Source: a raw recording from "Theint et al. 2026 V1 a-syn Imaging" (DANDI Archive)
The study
Thy1-jRGECO1a mice were injected in primary visual cortex (V1) with either alpha-synuclein pre-formed fibrils, which seed aggregates like those of Lewy body dementias, or a control solution, and imaged awake through a cranial window over the following months.

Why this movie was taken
It is one of many recordings of spontaneous and visually evoked activity, not chosen for what it shows. Mouse 305, awake and head-fixed, 3 months after injection; fibrils or control is not stated. Upper layers of V1. Left: jRGECO1a fluorescence, brighter when neurons and their processes fire; it does not report aggregates. Right: same field, dF/F against each pixel's 30th percentile in the clip, black 0% to white +60%; faint flickering grain is photon noise. By protocol, gratings drifting in one of 8 directions were shown to the opposite eye for 1 s, with 3 s of gray between; onsets and directions are not in the file. Excerpt of 59.6 s, 150 frames, 0.4 s apart (4 raw frames averaged, so fast events are blurred). Pixels 1.1 µm, each panel about 410 µm wide. Frames were rigidly aligned (shifts up to 12 raw pixels); motion in depth remains and bleaching is uncorrected. The picture may be rotated or mirrored.

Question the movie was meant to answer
What activity, if any, appears in V1 neurons and processes while gratings are shown, where and when?

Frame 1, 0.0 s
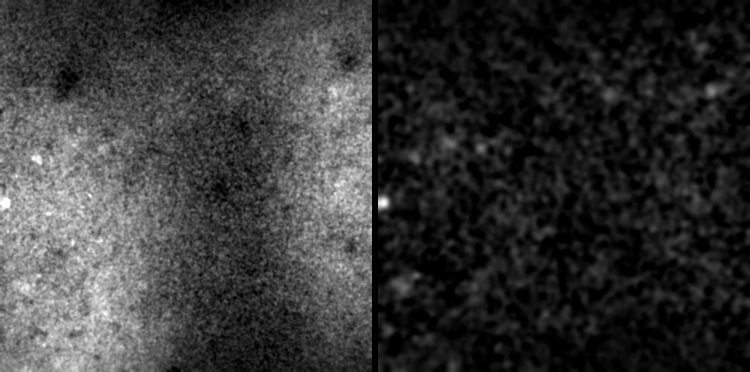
Excitatory neurons in upper V1 are mostly quiet here, with one conspicuous exception. Thy1 drives jRGECO1a mainly in pyramidal cells, whose somata, dendrites and axons weave a dense neuropil. Spikes open voltage-gated calcium channels, and synaptic input can add calcium through NMDA receptors. The indicator binds that calcium and brightens, then dims over hundreds of milliseconds as pumps and buffers clear it. In mouse V1, many such cells prefer particular grating directions, with neighbours often differing, so a grating should recruit a scattered subset, on top of activity tied to running and arousal. The experiment asks which elements fire in this awake animal, three months after fibrils or control.

The resting glow comes largely from unresolved neuropil, with few distinct somata. Small dark gaps are probably vessels or unlabelled cell bodies, and the broad dim band is probably the shadow of a vessel above, so weak signal there need not mean silent neurons.

One compact structure about 10 µm across, at the edge of the field, is far above its baseline: probably a small soma or a thick dendrite cut across, already active. A few weaker patches nearby may be mildly active or out-of-focus cells. Without stimulus times, none of this can be called visually evoked.

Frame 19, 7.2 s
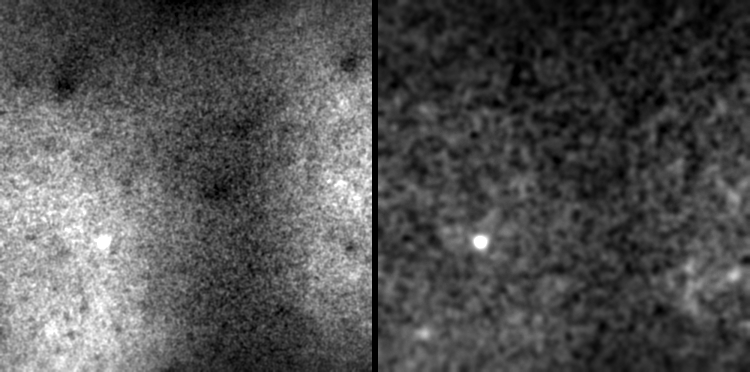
Activity here is sparse, and most elements are active only briefly. The structure active at the start is back near baseline by 1.2 s, as expected when spiking stops and calcium is pumped out and buffered. Another at the field edge is active at 3.2–4.0 s and again at 5.2–6.4 s, so it probably fires in repeated bouts. Two more compact elements are bright at 6.0 s and have faded by 7.2 s, when one about 15 µm across, in the bright neuropil beside the vessel shadow, reaches the top of the scale. This is probably a pyramidal neuron firing a burst; the same spot rose faintly at 3.6 s.

The neuropil also changes. It falls below baseline almost everywhere at 0.8 and 4.8 s, jumps up across the field at 5.2 s, subsides, and is rising broadly again by 7.2 s, most clearly in a patch across the shadow. Pooled axonal and dendritic activity, driven by a grating or by arousal, could do this, and movement in depth could contribute. The two lows lie 4 s apart, like the stimulus cycle, but the two strongest rises are only about 2 s apart, so this stretch cannot establish locking to it.

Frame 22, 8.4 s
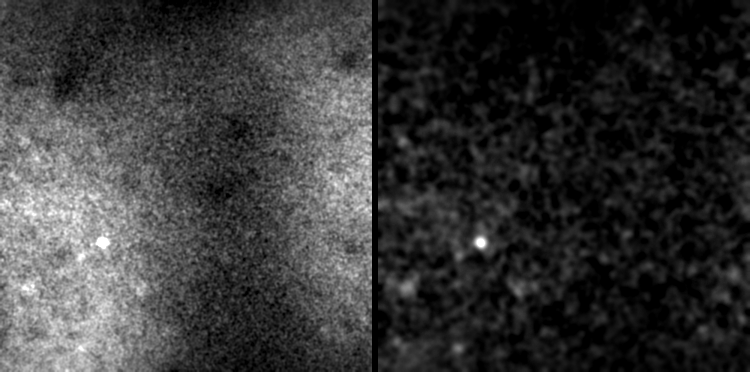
One neuron stays strongly active while the surrounding network falls quiet. The soma-sized element beside the vessel shadow is at the top of the scale through 8.0 s and only slightly smaller at 8.4 s, so its calcium has been high for more than a second. It is probably still spiking: in Thy1-jRGECO1a mice the signal of a responding cell halves within 110–180 ms of its last peak (PMC6181368), too fast for one early burst to last this long. The clipped scale hides how its firing varies.

Other elements are briefer. One at the field edge, where the structure active at 0.0 s lay, and a weaker one stand out at 7.6 s and are gone by 8.0 s, when small spots nearby brighten, then dim.

The neuropil peaks at 7.6 s, stays raised to 8.0 s, then drops across nearly the whole field within 0.4 s. The end of shared input could do this with so fast an indicator. The small vessel gaps soften only slightly, so movement in depth may add a little but is unlikely to cause the whole fall. The persistent cell, which keeps its signal through the drop, is the firmest evidence of activity here.

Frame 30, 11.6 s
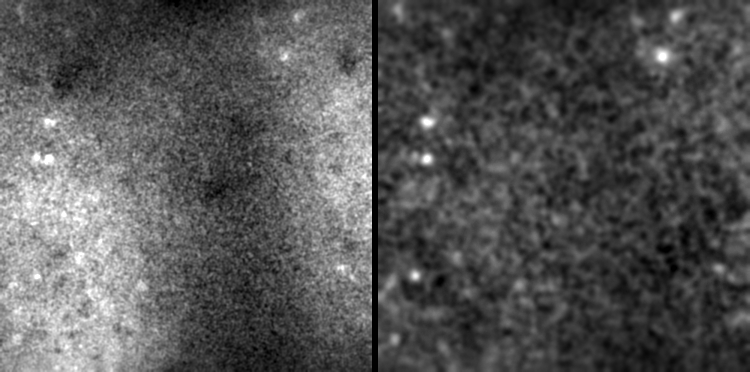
The network goes quiet, then recruits a new scattered set of cells as the neuropil rises. The persistently active neuron beside the vessel shadow dims from 8.8 s to a weak remnant at 9.6 s and is near baseline by 10.4 s. That is slower than jRGECO1a itself decays in these mice, so its spiking probably tailed off rather than stopping at once. The neuropil stays low from 9.6 to 10.8 s, while one compact element near the field's corner is strong from 9.2 to 10.4 s, so its activity is largely independent of the shared signal. Another at the shadow margin stands out briefly at 8.8 s.

At 11.2 s two other elements brighten as the neuropil begins to recover. By 11.6 s one of these is still bright and the other has faded, while several more stand out, including one across the shadow, and the neuropil is raised almost everywhere.

This rise comes 4.0 s after the last, which strengthens the case for a grating response without proving it. A different direction could recruit different cells, but arousal could too. The vessel gaps also lose contrast at 11.2–11.6 s, so some movement probably accompanies the rise.

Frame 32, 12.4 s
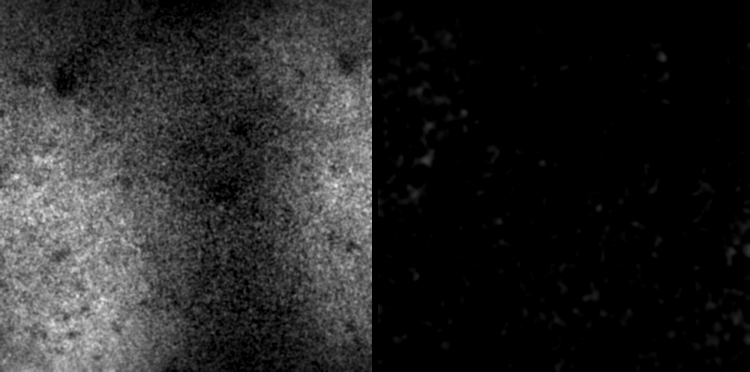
The scattered cells recruited at 11.6 s go quiet one by one, and the neuropil then falls silent with them. By 12.0 s the neuropil has partly fallen and most of the active elements have dimmed, as expected if spiking stopped and calcium was being cleared. One element in the bright neuropil stays at the top of the scale, so it was probably still firing.

By 12.4 s that element is only weakly raised, and the neuropil is below baseline almost everywhere. Clearance can account for so steep a drop: in Thy1-jRGECO1a mice the signal halves within 110–180 ms after a response (PMC6181368), so little should remain 0.4 s after spiking ends. A close neighbour of this element, a steady bright point in the fluorescence, is still there, and most small vessel gaps keep their contrast, so the tissue has probably not left the focal plane. Some gaps in the dim shadow look broader, and a small movement cannot be excluded.

The fall comes within a second of the rise, as at 8.4 s. A pause in shared input after each response would do this, and so would the end of a bout of arousal; the movie does not separate them.

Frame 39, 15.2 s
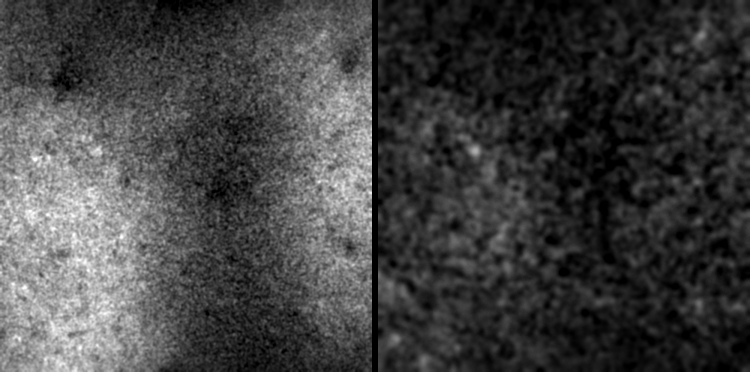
The neuropil recovers from its low, and one neuron stays active through most of the recovery while others join only briefly. A compact element near the margin of the vessel shadow, which stood out once at 8.8 s, is bright in every frame from 13.2 to 14.4 s. Since the indicator decays in a fraction of a second, it is probably firing repeatedly rather than clearing one burst. Several scattered elements peak at 13.6 or 14.0 s, one of them across the shadow, and a different one is strong at 14.4 s, consistent with sparse, changing recruitment.

The neuropil is moderately raised at 13.6–14.0 s. At 14.8 s the repeating element and the neuropil dim together, and both are up again at 15.2 s. Renewed spiking under a shared input would do this. The vessel gaps change little across the dip, which gives no sign that depth movement caused it.

The 15.2 s rise is strongest in the neuropil beside the shadow, a patchiness that favours real local activity. It falls 3.6 s after the 11.6 s rise, close to the stimulus cycle, but the smaller 13.6–14.0 s rise lies between them, so locking to gratings remains unproven.

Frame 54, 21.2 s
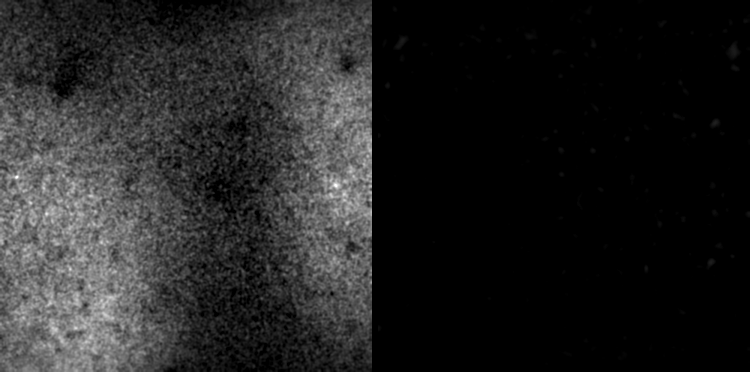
Sparse activity moves among cells while the neuropil rises twice more, then the network subsides into a field-wide low. At 15.6 s neuropil activity stays high only on one side of the vessel shadow, where a compact element near the field edge, also active at 6.0 s, fires strongly. The repeating neuron at the shadow margin dims at 16.0 s, is bright again at 16.8–17.2 s and is near baseline by 18.4 s, so it probably fires in separate bouts.

At 18.0 s the balance switches: the neuropil rises most across the shadow, with two compact elements there, one still bright at 18.4 s, and another at the opposite edge. By 19.2–19.6 s the neuropil is moderately raised on both sides. This comes about 4 s after the 15.2 s rise, which adds to the case for a grating rhythm, but the 18.0 s rise falls between, as the 13.6–14.0 s one did.

The neuropil then falls in steps from 20.0 s, and by 21.2 s nearly all the tissue is below baseline. The vessel gaps keep their contrast, so this is more likely a shared lull in activity than loss of focus, though small movement cannot be excluded.

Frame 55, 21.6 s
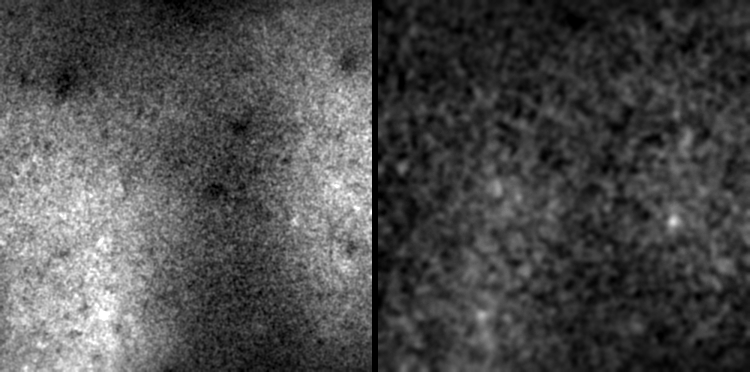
The network comes out of its lull together: within 0.4 s the neuropil goes from below baseline almost everywhere to clearly above it across the field. A synchronous wave of input onto axons and dendrites could raise jRGECO1a this fast. A return of the tissue to its earlier depth could also brighten it, and the gaps in the dim vessel shadow do look sharper. But vessel gaps over the tissue as a whole were no less distinct in the low frame than now, so refocusing is unlikely to explain most of the rise.

The rise comes about 2 s after the one at 19.2–19.6 s. Like those at 5.2, 13.6–14.0 and 18.0 s it falls between the rises spaced about 4 s apart, so there may be two rises per cycle, or activity unrelated to the gratings.

Two compact elements on opposite sides of the shadow stand clearly above the neuropil around them, so they are probably active somata or thick dendrites. The one across the shadow was also active at 14.0 s, so it is probably a repeatedly recruited cell.

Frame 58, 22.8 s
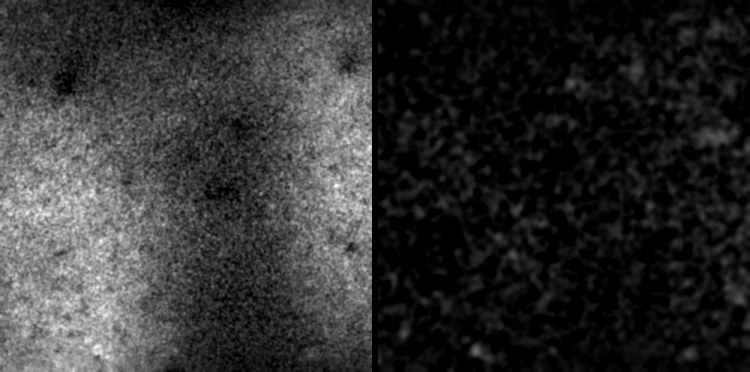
A small group of neurons or processes across the vessel shadow becomes active together, just before activity falls across the field. At 22.0 s several compact elements there stand out, three of them within about 45 µm, while the neuropil is only modestly raised, so their calcium rise is local. Shared input could recruit such a cluster, and nearby V1 cells tend to share tuning (PMC4974656), but spots this small could also be branches of one cell. The two elements already bright at 21.6 s, one on each side of the shadow, remain raised, which supports real activity.

By 22.4 s nearly all of this is lost within one frame, and the neuropil falls most on the side opposite the cluster. The vessel gaps are at least as distinct as before, so this is more likely spiking and shared input ending, with an indicator that decays in a fraction of a second, than a shift in depth. The neuropil stays low at 22.8 s. One compact element near the field's corner is bright only at 22.4 s and is probably firing briefly as the rest fall quiet, while another near the edge is weakly raised.

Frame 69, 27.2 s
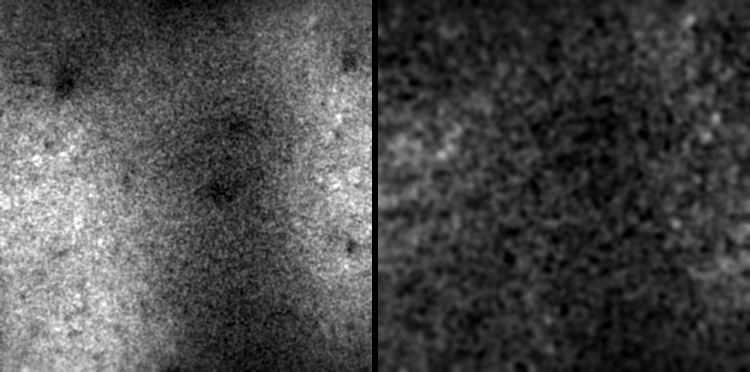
The network recruits a few cells, falls quiet, then becomes broadly active again. At 23.2 s the neuropil rises with several weak elements, and at 23.6 s two compact ones roughly 35 µm apart stand out beside the shadow, one more strongly. The stronger is the soma that fired through 7.2–9.2 s, and it begins again 16 s later, the length of four stimulus cycles. It stays up at 24.0 s and is gone by 24.4 s. This could be a cell driven by a recurring grating, though one repeat is weak evidence.

Signal then stays near or below baseline through 25.6 s, lowest across the shadow at the end. A spontaneous or post-stimulus lull would do this; movement in depth may contribute.

Activity returns first on the soma's side at 26.0 s, as a neuropil patch with two active elements, then across the shadow at 26.4–26.8 s. By 27.2 s the neuropil is raised widely, most in a patch beside the shadow, and small elements stand out on both sides. This unevenness favours real pooled input. The 23.2 and 27.2 s rises continue the roughly 4 s spacing from 19.2 s, strengthening the case for grating responses, still without proof.

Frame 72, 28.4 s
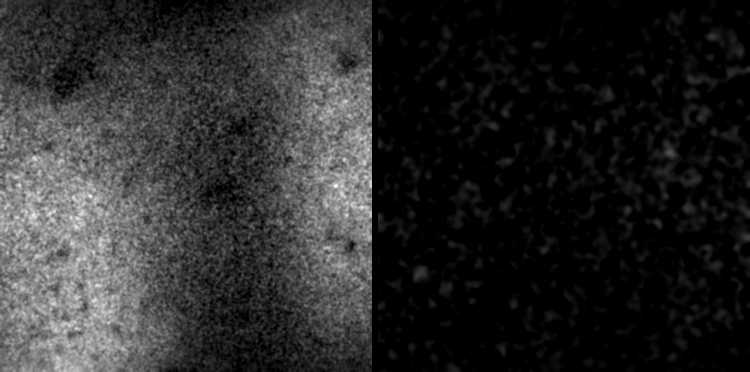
The broad activity ends in two stages, first a local fade and then a loss across the field. At 27.6 s the strongest neuropil patch beside the vessel shadow has dropped to the level of its surround, while the neuropil as a whole stays modestly raised and sinks further by 28.0 s. A patch that fades before its neighbours fits local input ending and calcium being cleared. A few weak elements across the shadow stand out at 27.6 s and are gone by 28.0 s.

By 28.4 s nearly all the tissue is at or below baseline. The vessel gaps soften a little at 28.0 s, when some movement is likely, but are distinct again at 28.4 s, so the low itself is probably reduced activity rather than lost focus. Only a faint compact element remains in the bright neuropil, near one weakly raised at 28.0 s.

Similar falls followed the 7.6 and 11.6 s rises by about a second, so the fall may belong to the response: excitation ending, perhaps followed by suppression. Arousal ebbing after each rise could look the same.

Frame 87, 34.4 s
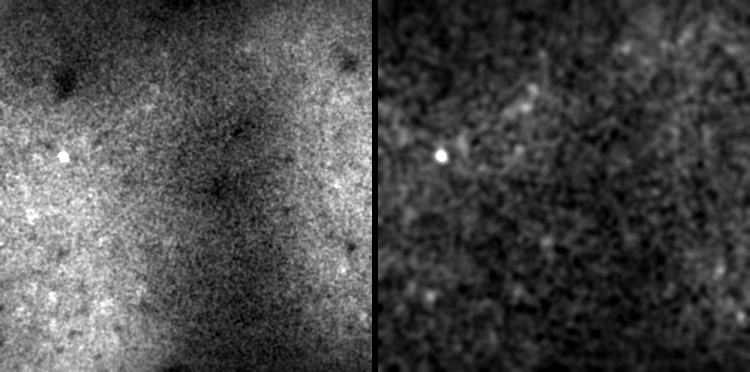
The network passes through a long low period, then one neuron becomes strongly active as local neuropil activity returns. After a brief recovery at 28.8 s, with a small active patch near the shadow margin, nearly all the tissue is below baseline from 29.2 to 30.8 s and again at 32.4 s. Vessel gaps soften only slightly, so reduced activity is the likelier reason, with movement in depth perhaps adding to it. Between these lows, at 31.2–32.0 s, a few compact elements near one field edge brighten, with a weak, uneven neuropil rise at 31.6 s.

By 33.2–33.6 s the neuropil is modestly raised with other elements active. At 34.4 s a soma-sized element in the bright neuropil goes from indistinct to the top of the scale, far above its neighbours, so it is probably a pyramidal neuron firing a burst. Weaker signals at the same spot at 7.6 and 23.2 s suggest it fires repeatedly. An oblique streak near the shadow margin also rises, possibly a dendrite or a row of active processes.

The 31.6 s rise keeps the roughly 4 s spacing but is weak, and the stronger one at 34.0–34.4 s falls between, so the case for grating responses gains little.

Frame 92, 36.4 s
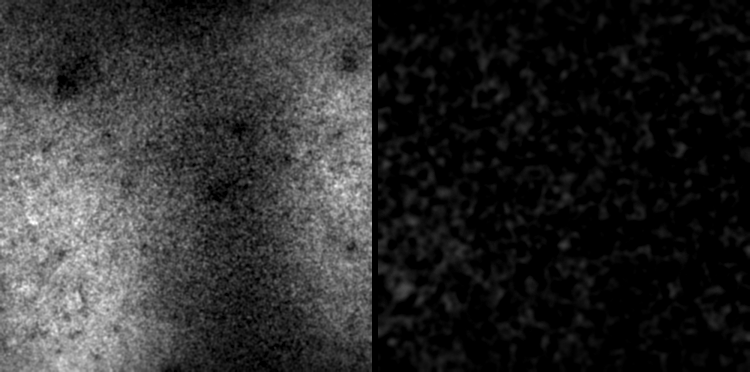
The strongly firing neuron fades as the surrounding signal falls, then activity passes to other cells. The burst seen at 34.4 s is reduced to a weak remnant at 34.8 and 35.2 s, while nearly all the neuropil falls toward baseline. So steep a first drop needs no movement: in Thy1-jRGECO1a mice the signal halves within 110–180 ms after a response (PMC6181368), and the vessel gaps are as distinct at 34.8 s as before, so the focal plane held.

At 35.2 s, while the neuropil is still low, a different compact element in the bright neuropil brightens. It stays up through 36.0 s as the neuropil rises and falls around it, so its sustained firing is probably real; the same site was active at 6.0, 15.6 and 31.6–32.0 s. Nearer the shadow, one element is raised at 35.6 s and a second, about 18 µm away, at 36.0 s.

The neuropil rise peaks at 35.6 s, strongest on that side, 4.0 s after the one at 31.6 s, a good fit to a grating rhythm. By 36.4 s these elements and the neuropil are near or below baseline, again about a second after the rise.

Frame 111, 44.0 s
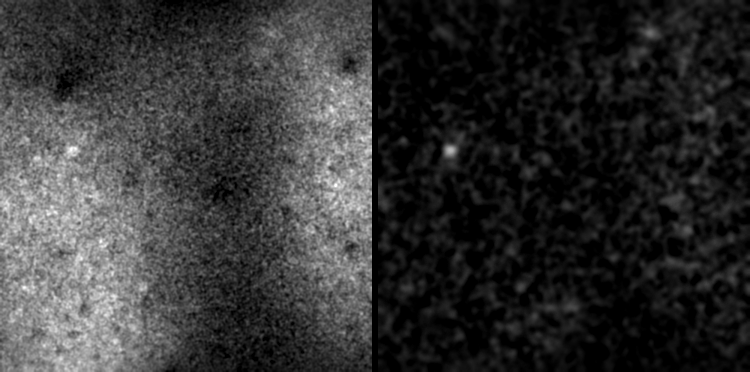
The network passes from a low period into a strong burst by one recurring neuron and then several rounds of sparse firing. Signal is weak at 37.6 s and near or below baseline at 38.8 s. At 39.2 s, before the neuropil has risen much, the soma beside the vessel shadow that fired at 7.2 and 23.2 s reaches the top of the scale, and stays there at 39.6 s. It has now started three bouts 16 s apart, the length of four stimulus cycles, so a recurring grating is a plausible drive.

The neuropil rises at 39.6 s, 4.0 s after the last rise. By 40.0 s the soma is weaker, still raised, and several compact elements are active near the field edge about 90 µm away, three within about 30 µm; they could be neighbouring neurons or branches of fewer cells. Signal is below baseline almost everywhere at 40.4–40.8 s.

One element fires at 41.2 s and is gone by 41.6 s. At 42.0 s the neuropil rises again, most across the shadow, and the recurring soma is briefly active off its 16 s spacing; at 42.4 s a different element is strong. A further rise at 43.2–43.6 s restores the 4 s spacing. By 44.0 s it has faded, and the cell of 41.2 s fires again, probably a pyramidal neuron bursting.

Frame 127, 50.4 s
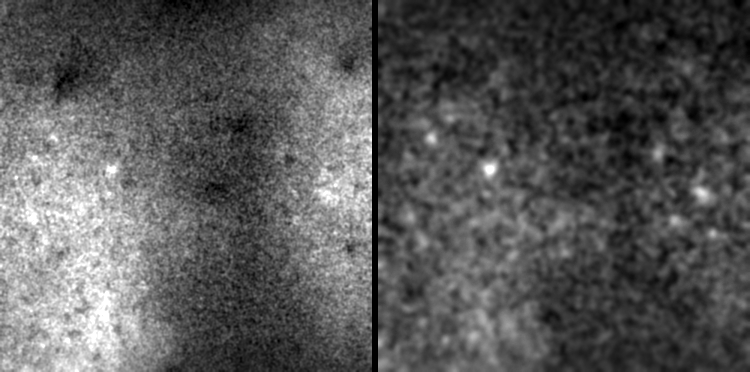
The network alternates between field-wide lows and active periods, the last the strongest. The neuron active at 44.0 s has faded by 44.4 s, and nearly all the tissue is below baseline through 45.2 s. At 45.6–46.0 s the neuropil is raised and small elements stand out on both sides of the vessel shadow. A second rise follows at 47.2 s, with only one weak element, so most of these cells probably fired only briefly.

Signal is below baseline from 48.0 to 49.2 s. The vessel gaps change little, so this probably reflects low activity more than lost focus. At 49.6 s the neuropil recovers and a soma-sized element in the bright region becomes active; it stays up at 50.0 s and reaches the top of the scale at 50.4 s, as the neuropil also peaks there, so it is probably a pyramidal neuron in a burst of nearly a second. It lies about 50 µm from the cell active at 44.0 s; others fire across the shadow.

The rises at 43.6 and 47.2 s continue the roughly 4 s series, while those at 42.0, 46.0 and 50.4 s form a second one about 2–3 s later. Two rises per cycle fit a grating rhythm, but without onsets this does not prove one.

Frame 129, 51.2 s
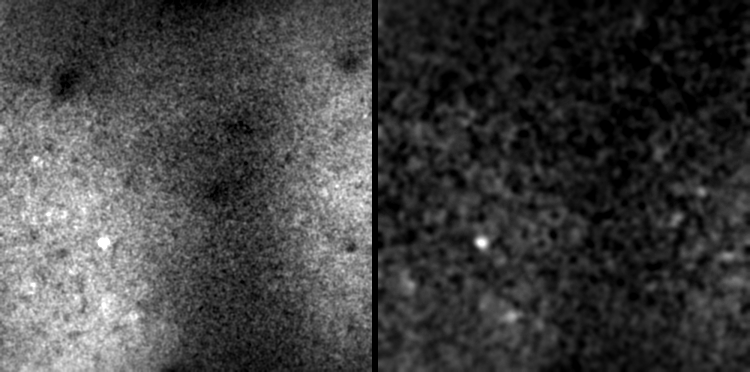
Activity passes between cells while the neuropil falls. The neuron bursting at 50.4 s is much weaker by 50.8 s, and a weaker element on its side is gone, although the neuropil drops only modestly. An indicator that halves its signal in 110–180 ms in these mice (PMC6181368) allows this if spiking simply stopped, and the vessel gaps give no sign of a change of depth. Across the vessel shadow, small elements already active at 50.4 s stay up or brighten at 50.8 s and another appears near the field edge. They could be neighbouring neurons or branches of fewer cells; the opposite behaviour of the two sides fits local firing.

By 51.2 s that cluster has nearly faded and the neuropil is lower. A soma-sized element about 80 µm from the earlier burst reaches the top of the scale as the neuropil falls around it. It is the recurring neuron beside the shadow, the one that fired from 7.2, 23.2 and 39.2 s and briefly at 42.0 s. This bout breaks its 16 s spacing, so it is probably a pyramidal neuron that also answers other gratings, or fires spontaneously.

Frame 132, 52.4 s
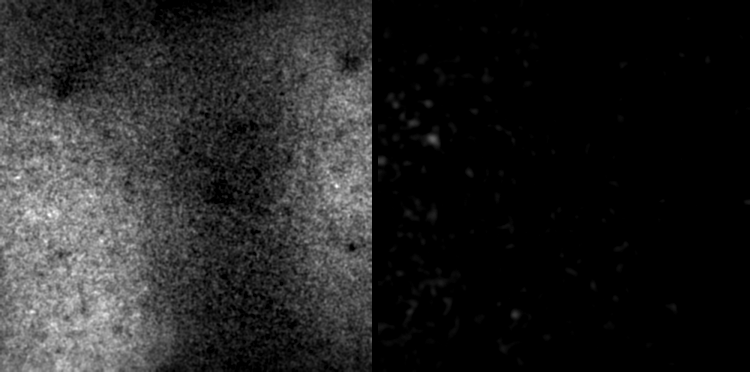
The network runs down from its active period in steps, as firing cells clear their calcium and shared input ends. The recurring soma at the top of the scale at 51.2 s is dimmer at 51.6 s and indistinguishable from its surround by 52.0 s, as expected at the end of a brief burst.

A weaker compact element about 90 µm away is still up at 51.6 s and fades more slowly, so it probably went on firing a little longer. Another, diffuse at 51.2 s, stands out as a compact spot at 51.6 s and is gone by 52.0 s; it may have fired briefly.

The neuropil falls first across the vessel shadow and is below baseline almost everywhere by 52.4 s. A fall that reaches one side before the other fits input ending unevenly. Vessel gaps soften slightly at the end, so movement in depth may add a little, and this low is not secure evidence of complete silence. One faint compact element in the bright neuropil stands out at 52.4 s, possibly newly active.

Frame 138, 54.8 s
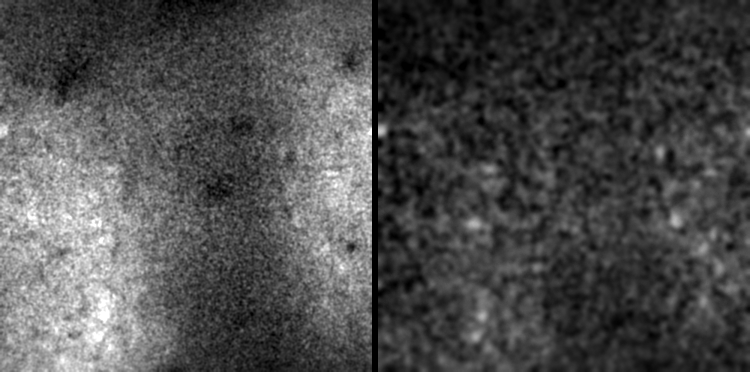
The network stays in its low state for about a second, then one cell fires briefly before broad activity returns. Nearly all the tissue is at or below baseline from 52.8 to 53.6 s, and the faint element of 52.4 s is gone. At 54.0 s a compact element about 10 µm across brightens in the bright neuropil while its surround stays dark, probably a small soma or thick dendrite firing; the same site was active at 45.6 s. It is almost lost by 54.4 s, as expected of a brief burst with so fast an indicator. Another element about 20 µm away is bright by 54.8 s, so activity may pass locally.

The neuropil starts rising at 54.4 s across the shadow and by 54.8 s is raised almost everywhere, with elements bright on both sides. The vessel gaps are no sharper than before, so pooled input, not refocusing, probably drives the rise. Matching spots at opposite field edges may be one structure, wrapped by alignment. The rise comes about 8 s after the 47.2 s one, two grating cycles, with the 50.4 s peak between them.

